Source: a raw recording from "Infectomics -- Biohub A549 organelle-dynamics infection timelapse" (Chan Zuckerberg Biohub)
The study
Live A549 human lung adenocarcinoma cells with a fluorescent organelle reporter are imaged in 3D over time on Mantis, a label-free and light-sheet microscope, to follow organelles with and without flavivirus infection. With this marker, the archive lists uninfected control and dengue (MOI 5) fields, 12 of each.

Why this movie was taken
It is one of many fields, an uninfected comparison (no virus or vehicle added) for the dengue wells; nobody chose it for its content. Top: fluorescence, green = TOMM20 (mitochondria), magenta = mCherry viral infection sensor. From general knowledge, not the record, such sensors are anchored in the endoplasmic reticulum and enter the nucleus once viral protease cuts them. Bottom: label-free phase of the same field, one plane. 33 frames, 28.3 min apart, 3.5 to 18.58 h after the plate's other wells were infected (the archive's time taken as the first frame); 0.178 µm per pixel. Fluorescence is a projection that may miss part of the cells' depth, shown with gamma 0.7 and fixed contrast; bright parts can saturate. Bleaching, drift and focus are uncorrected. Fields of a well may overlap.

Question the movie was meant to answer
Without virus, how do the mitochondria, the sensor's location and brightness, and the cells' shape, number and position behave over about 15 h, and does anything change?

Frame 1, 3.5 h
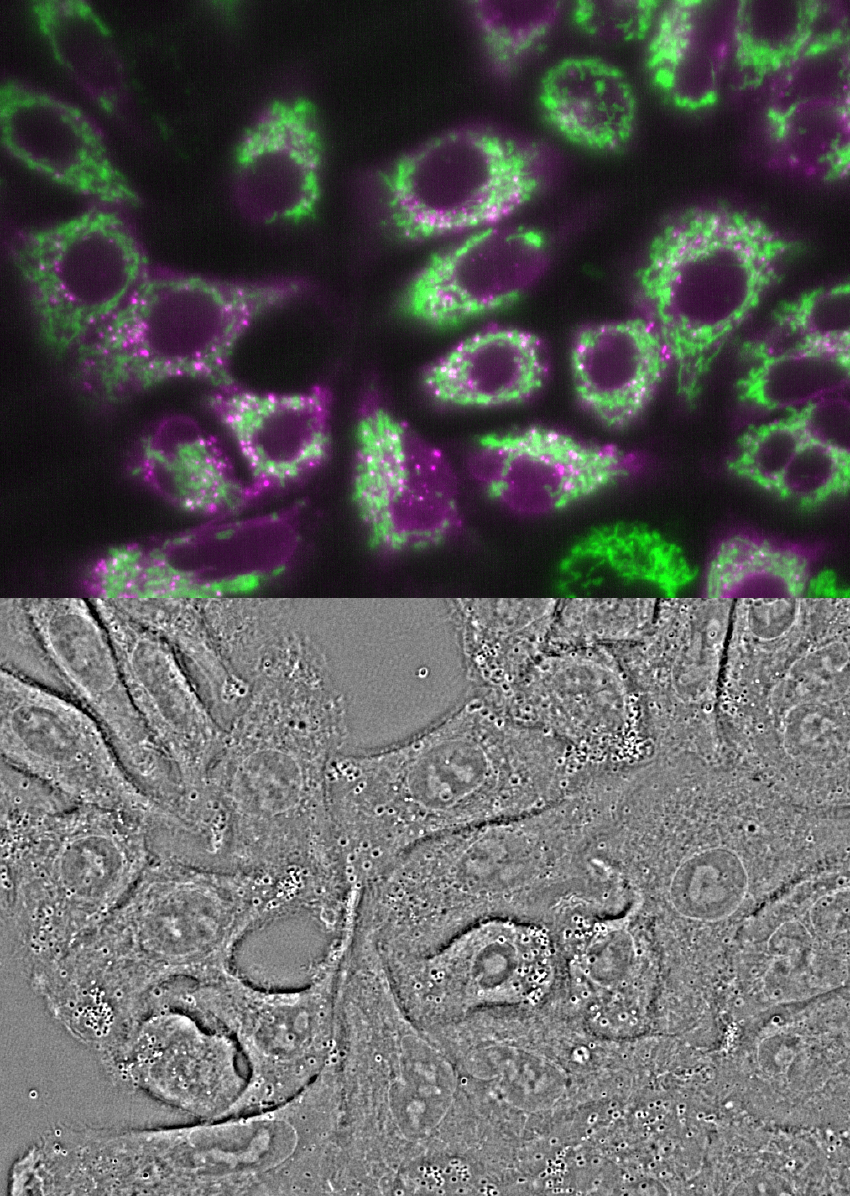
These are A549 cells, a lung adenocarcinoma line with alveolar type II features, growing as a nearly confluent epithelial sheet with a few cell-free gaps. TOMM20, part of the protein import complex in the mitochondrial outer membrane, marks a network that normally moves along microtubules, fuses and divides. The mCherry sensor should stay tethered to the ER until a flavivirus protease releases it to the nucleus. With no virus here, the field tests how far these readouts drift on their own through growth, migration and division.

The cells look healthy and mostly in interphase: phase shows flat, spread bodies, smooth nuclear envelopes and distinct nucleoli. Mitochondria crowd around the nuclei, often packed to one side, with separate tubules where the network thins, so there is no sign of wholesale fragmentation. Refractile granules cluster in many cells, possibly lipid droplets or other vesicles.

The sensor forms a diffuse haze plus bright puncta among the mitochondria, probably lysosomes or aggregates, since mCherry resists acid degradation. Nuclear areas already carry a dim signal, which could be ER above or below in the projection or some free mCherry, so nuclear haze alone cannot signify infection. Expression varies: one strongly TOMM20-positive cell shows almost no sensor.

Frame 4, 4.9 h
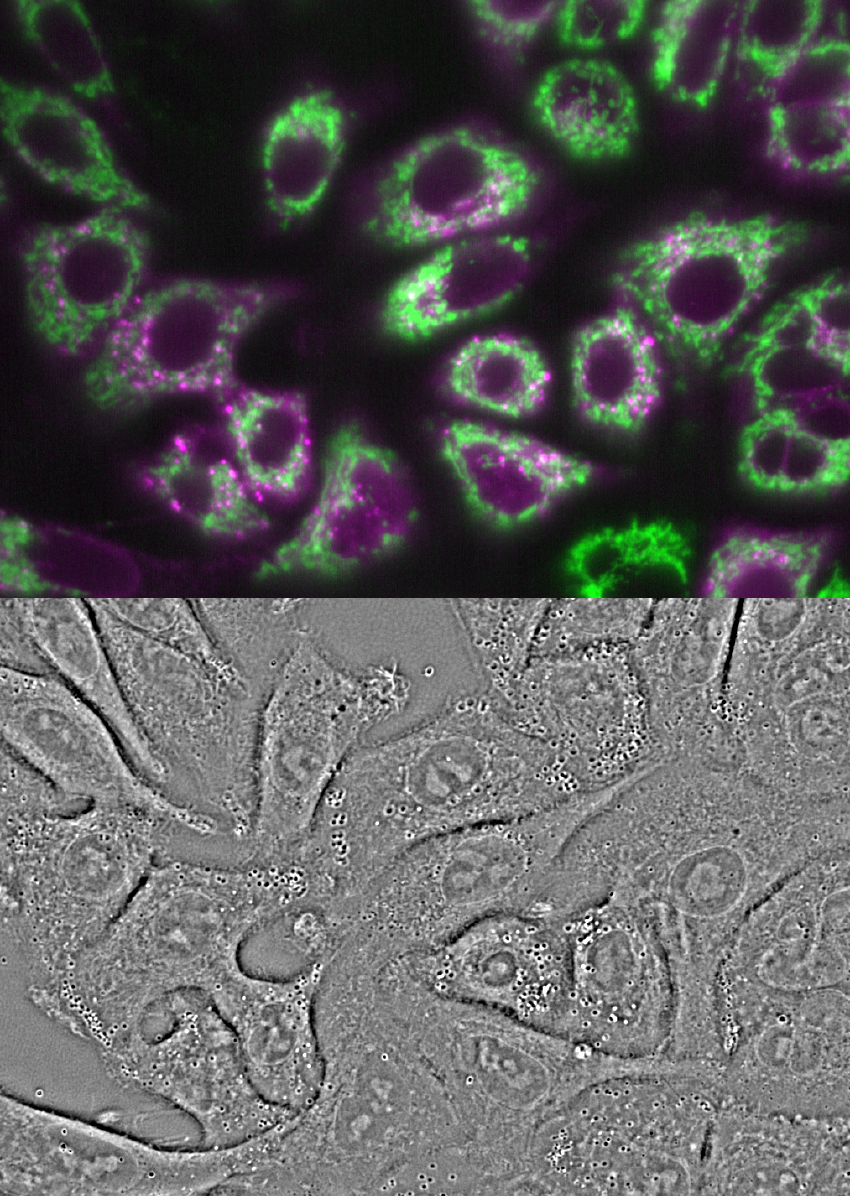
The sheet is remodelling without dividing or dying: over about 1.4 h the cells crawl, change shape and carry their mitochondria with them. The cell bordering the upper gap draws in from a broad, flat shape to a spindle and pushes a ruffled tip into the open space, while its mitochondria go from a cap on one side of the nucleus to a ring around it. Two granule-rich cells in the centre close up against each other.

Just below them, one cell draws its compact mitochondrial block into long parallel strands reaching toward a tapering end, probably along microtubules as the cell re-polarises. Its neighbour's one-sided pack spreads around the nucleus. The one-sided packing noted earlier is therefore a passing arrangement in some cells, and tubules remain without general fragmentation.

Sensor puncta reshuffle among the mitochondria, but nuclear areas stay dim, with no clear nuclear accumulation, as expected without viral protease.

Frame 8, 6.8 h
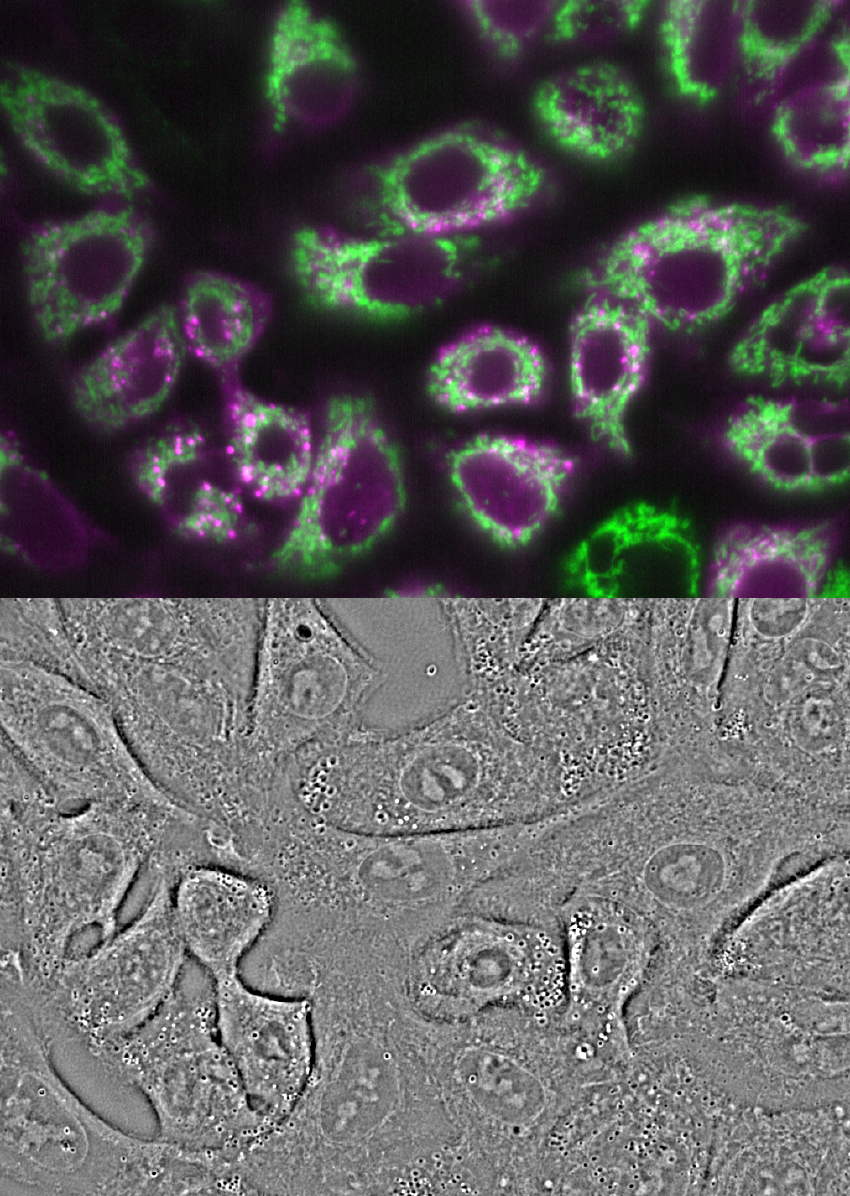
The uninfected sheet is proliferating: one cell on the left, bordering a cell-free gap, completes a division. It is still flat at 5.4 h, round with retraction fibres anchoring it at 5.9 h, and two cells by 6.3 h, so rounding and cleavage take under an hour. Its mitochondria are scattered around a dark centre while it is round, then split between the daughters. Sensor puncta already crowd on opposite sides of that dark centre at 5.9 h, probably near the spindle poles. At 6.3 h they form bright bars on either side of each daughter's narrow dark nuclear area, and by 6.8 h they have loosened into spots beside nuclei that are reappearing in phase. The puncta therefore stay next to the chromosomes rather than among them, as expected for vesicles or ER. Without a nuclear outline, such a central cluster could still be mistaken for nuclear sensor entry.

Elsewhere the cells keep crawling. The central cell with the one-sided pack moves about 13 µm leftward with its mitochondria ahead of the nucleus, and the right-hand granule-rich cell draws its mitochondria into a tapering tail. Both arrangements probably follow cell polarity along microtubules. Interphase nuclei stay dim.

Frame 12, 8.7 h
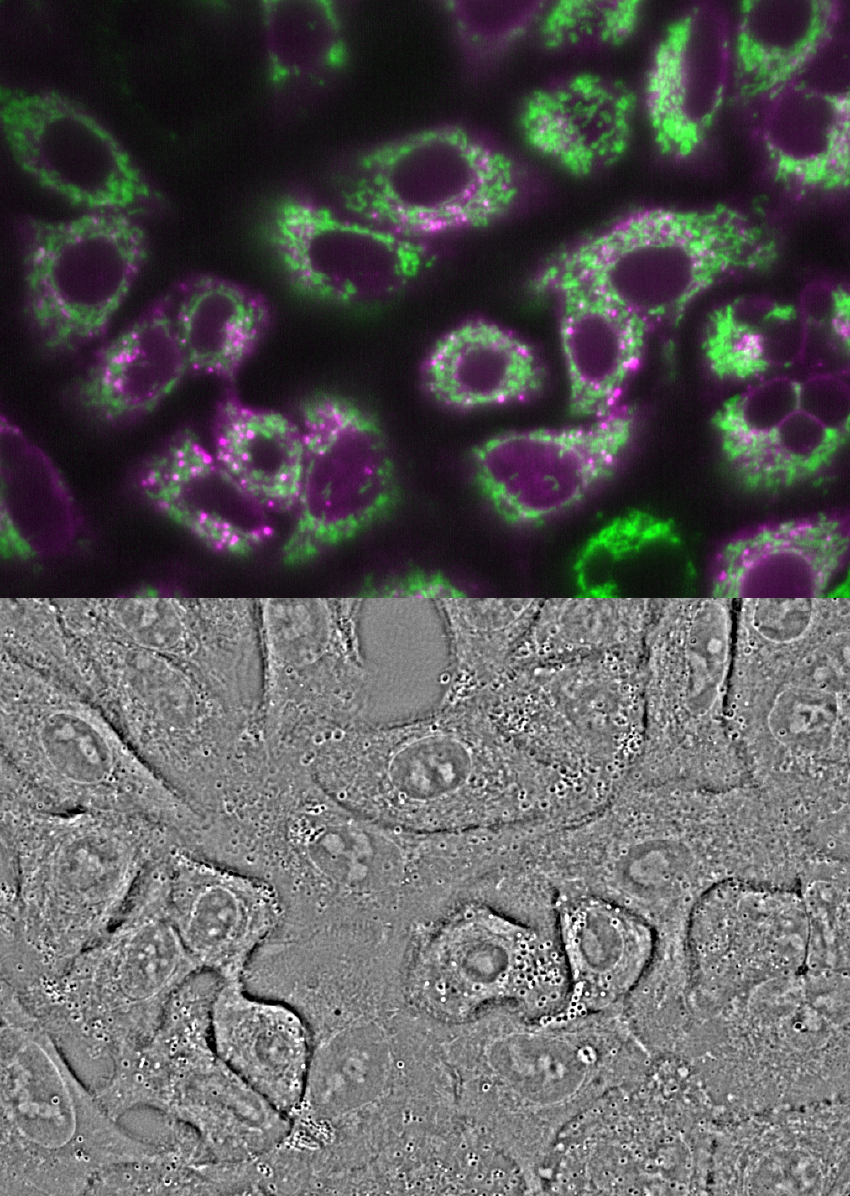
A second uninfected cell divides, at the right edge. It is still one broad cell with a thick phase border at 6.8 h, two rounded daughters by 7.3 h, and flattening again by 8.2 to 8.7 h. Its mitochondria are partitioned to both daughters. The parent already holds a bright sensor cluster at 6.8 h, and from 7.7 h the left daughter gathers one beside its dark nuclear area, with mitochondria packed around it. That position suggests vesicles or ER collected near the centrosome, which would be inherited and regathered rather than made by the division. In the first pair the bars have dispersed: smooth nuclei with nucleoli have re-formed, with sensor mainly around them. None of this resembles protease-driven entry, since interphase nuclei stay dim.

The cells also close space. The granule-rich cell beside the left gap flattens, its two mitochondrial clumps become a ring around an elongated nucleus, and the gap shrinks to remnants.

Near the centre, one granule-rich cell retracts its mitochondrial tail, re-extends it at 7.7 h and withdraws it again, while the cell below sends mitochondria toward it. Such reversals probably reflect exploratory protrusion.

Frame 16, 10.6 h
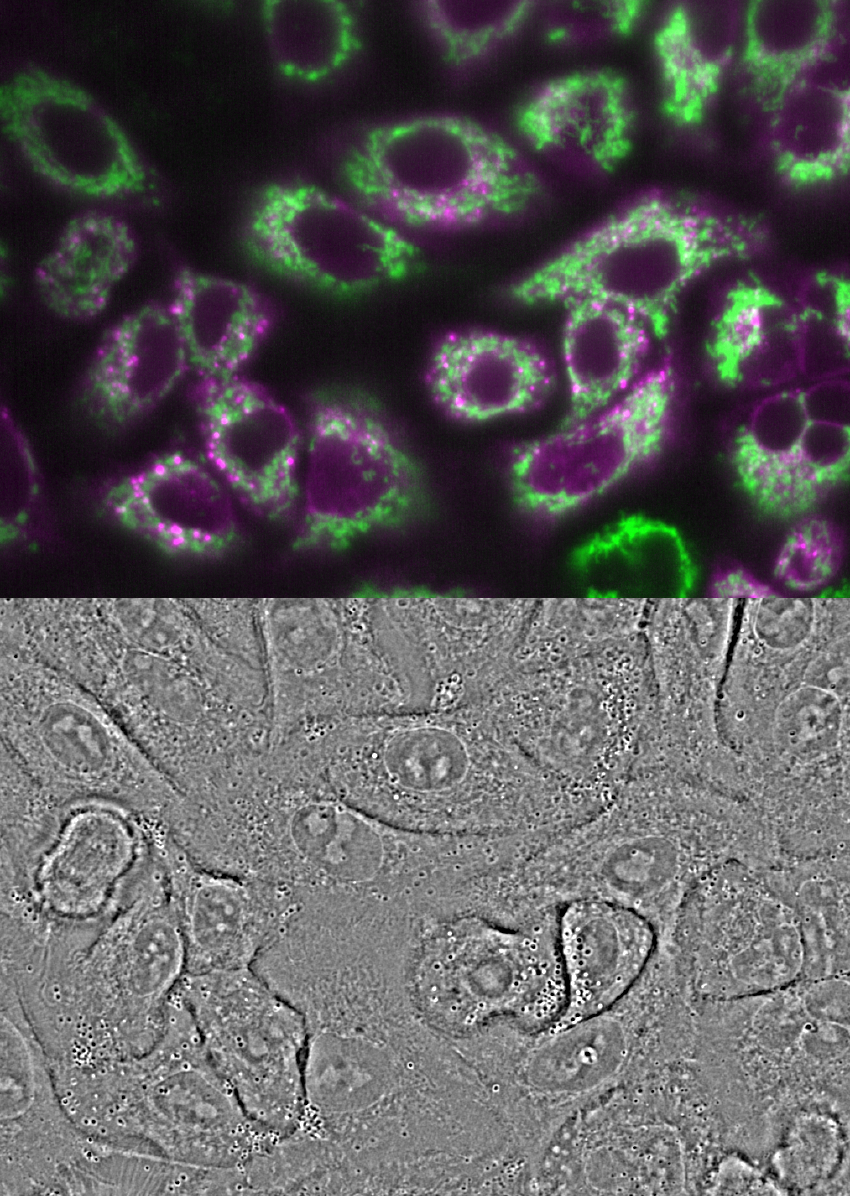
The uninfected sheet enters a further round of divisions while its remaining gaps close. At the lower right, a cell still flat at 9.6 h is rounding at 10.1 h and forms two rounded bodies by 10.6 h; in the one mostly in view, mitochondria ring a small dark nuclear area and sensor puncta gather along its side. On the left, another cell stays flat until 9.6 h, rounds at 10.1 h and looks slightly waisted at 10.6 h. Its mitochondria now fill a compact body without a clear nuclear void, consistent with mitosis and probably early cleavage.

Neighbours spread into the upper gap within about an hour, and a granule-rich cell at lower left flattens. Near the centre, a thin mitochondrial strand reaches down beside a neighbour by 9.6 h and has shortened by 10.6 h, while the cell below packs mitochondria into its tapering end.

Interphase nuclei stay dim. The right-edge daughter keeps its sensor cluster beside a dark nuclear area, ringed by mitochondria, well after spreading. The gathering is therefore not only a passing effect of division; a lasting cluster near the centrosome, perhaps of lysosomes or Golgi-derived vesicles, would fit.

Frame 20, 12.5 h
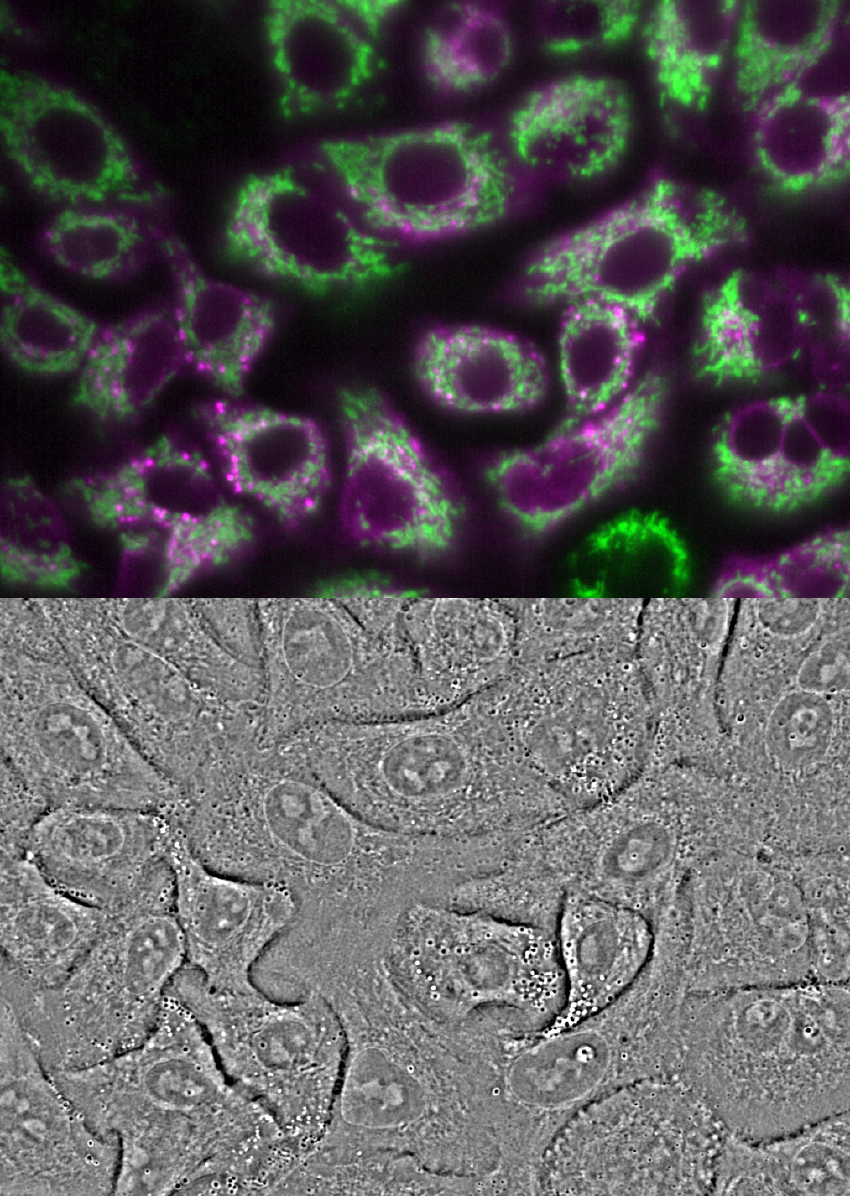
The uninfected sheet keeps cycling, and the left-hand division is now confirmed. The cell that was waisted at 10.6 h is two rounded bodies by 11.0 h, and by 12.5 h both have spread, each with a ring of mitochondria around a nucleus with nucleoli. Neither shows a strong sensor cluster, so that pattern is common but not obligatory. The lower-right daughters flatten too. Two cells at the field edges also pass through mitosis. One at the upper edge is round at 11.0 to 11.5 h, briefly reopening the gap there, and has spread by 12.5 h with sensor gathered beside its nucleus. One at the lower left, flat with clear nucleoli at 10.6 h, pulls in at 11.0 h, is round on retraction fibres at 11.5 h and is flat again by 12.0 h. Each flat cell is probably one daughter whose sister lies outside the field.

Near the right edge, one cell appears multinucleate or deeply lobed: two nuclear profiles lie in view and a third reaches the field edge. Thin sensor rims outline them and meet in a Y, fitting an ER-anchored protein in the continuous nuclear envelope, and a mitochondrial tuft grows into a cleft between them.

Two interphase cells, low in the centre, keep brighter nuclear-area haze than their neighbours, as they have since the first frame. The haze shows no clear rise that would suggest cleavage of the sensor.

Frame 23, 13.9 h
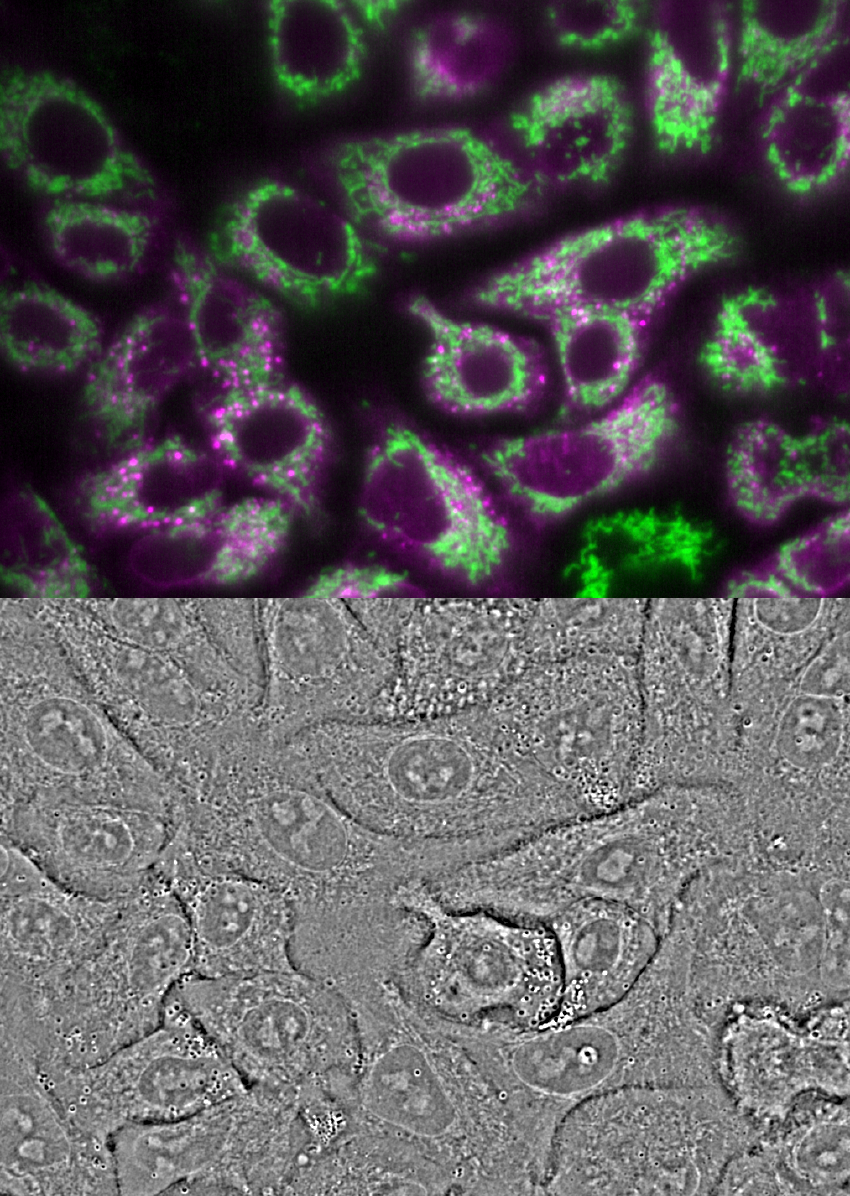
The cell with several nuclear outlines near the right edge now enters mitosis. At 13.4 h it is still flat and sensor still rims its nuclei, but phase no longer shows their nucleoli or smooth envelopes, as expected in prophase when nucleoli disassemble and chromatin condenses. By 13.9 h it has pulled in behind a thick, bumpy phase border, every rim is gone, and mitochondria spread across a two-lobed body. Loss of all the outlines within one frame fits synchronous envelope breakdown in a shared cytoplasm. Division is not yet complete, so a contraction alone is not fully excluded.

The central granule-rich cell re-polarises more slowly, extending a narrow process away from its neighbour. Sensor signal marks its tip at 12.9 h and mitochondria have entered its base by 13.9 h, so ER-rich cytoplasm probably leads. The cell below withdraws its upper mitochondrial strand and packs mitochondria at the opposite end.

That cell's nuclear haze persists without a clear rise. The upper-edge cell thought to be a daughter develops refractile vesicles and diffuse sensor over its nuclear area, another reason to avoid reading nuclear-area signal as infection.

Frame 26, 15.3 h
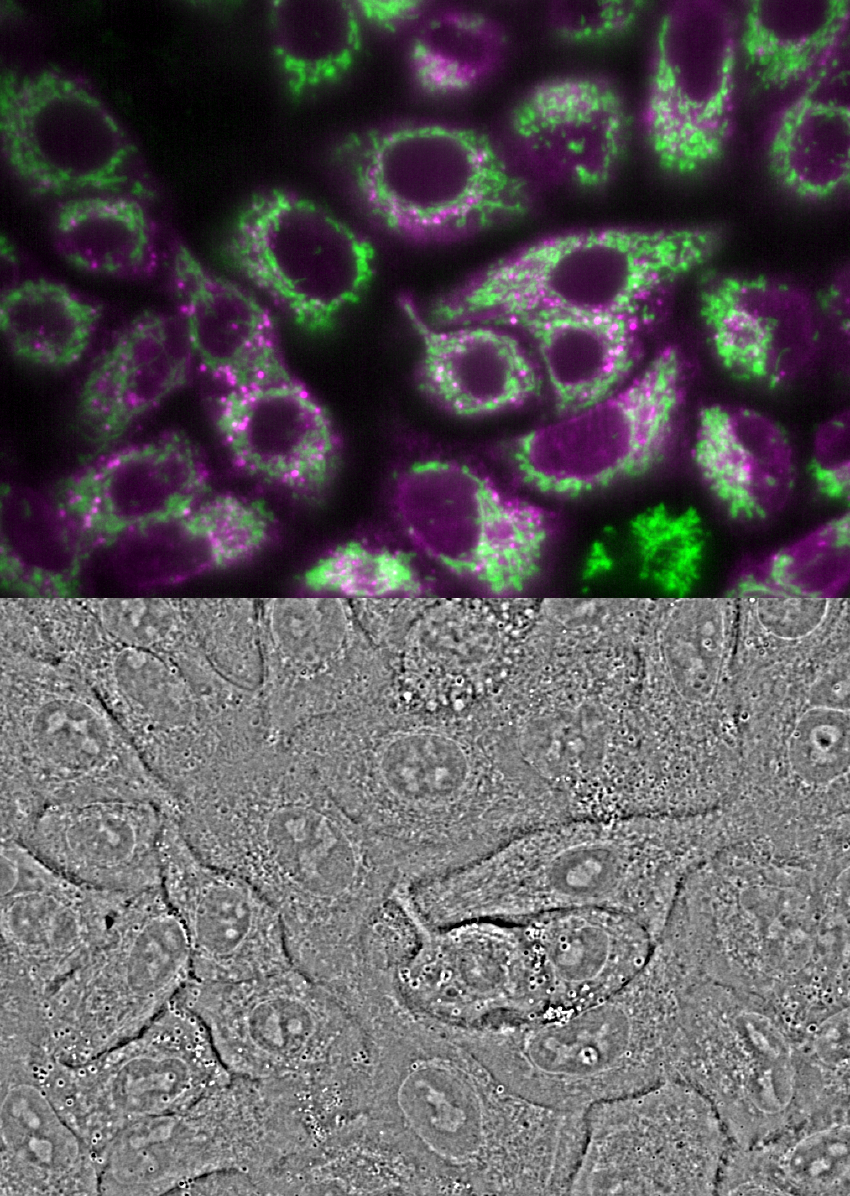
The doubtful cell near the right edge was in mitosis, not stress contraction: its two lobes are separate bodies by 14.3 h, so the two-lobed shape at 13.9 h was probably already cleavage. At 14.3 h the daughter more fully in view shows two dark nuclear areas with a bright sensor cluster between and beside them. By 14.8 h the cluster has loosened into the mitochondrial pack, and by 15.3 h phase shows either one deeply waisted nucleus or two touching ones, each lobe with a nucleolus. A multinucleate or lobed parent has thus made a daughter whose nucleus is lobed again. The chromosomes may have shared one spindle and been wrapped unevenly as the envelope re-formed, but DNA is unlabelled. The sensor peak is again beside nuclei, not inside them.

The central granule-rich cell thins its process to a thread while its body stays put and flattens. This weakens the earlier reading of re-polarisation; a tethered, retracting process is more likely.

The low central cell redistributes mitochondria along its nucleus. Its nuclear-area haze is faintly streaked, fitting ER over or under the nucleus better than freely diffusing mCherry.

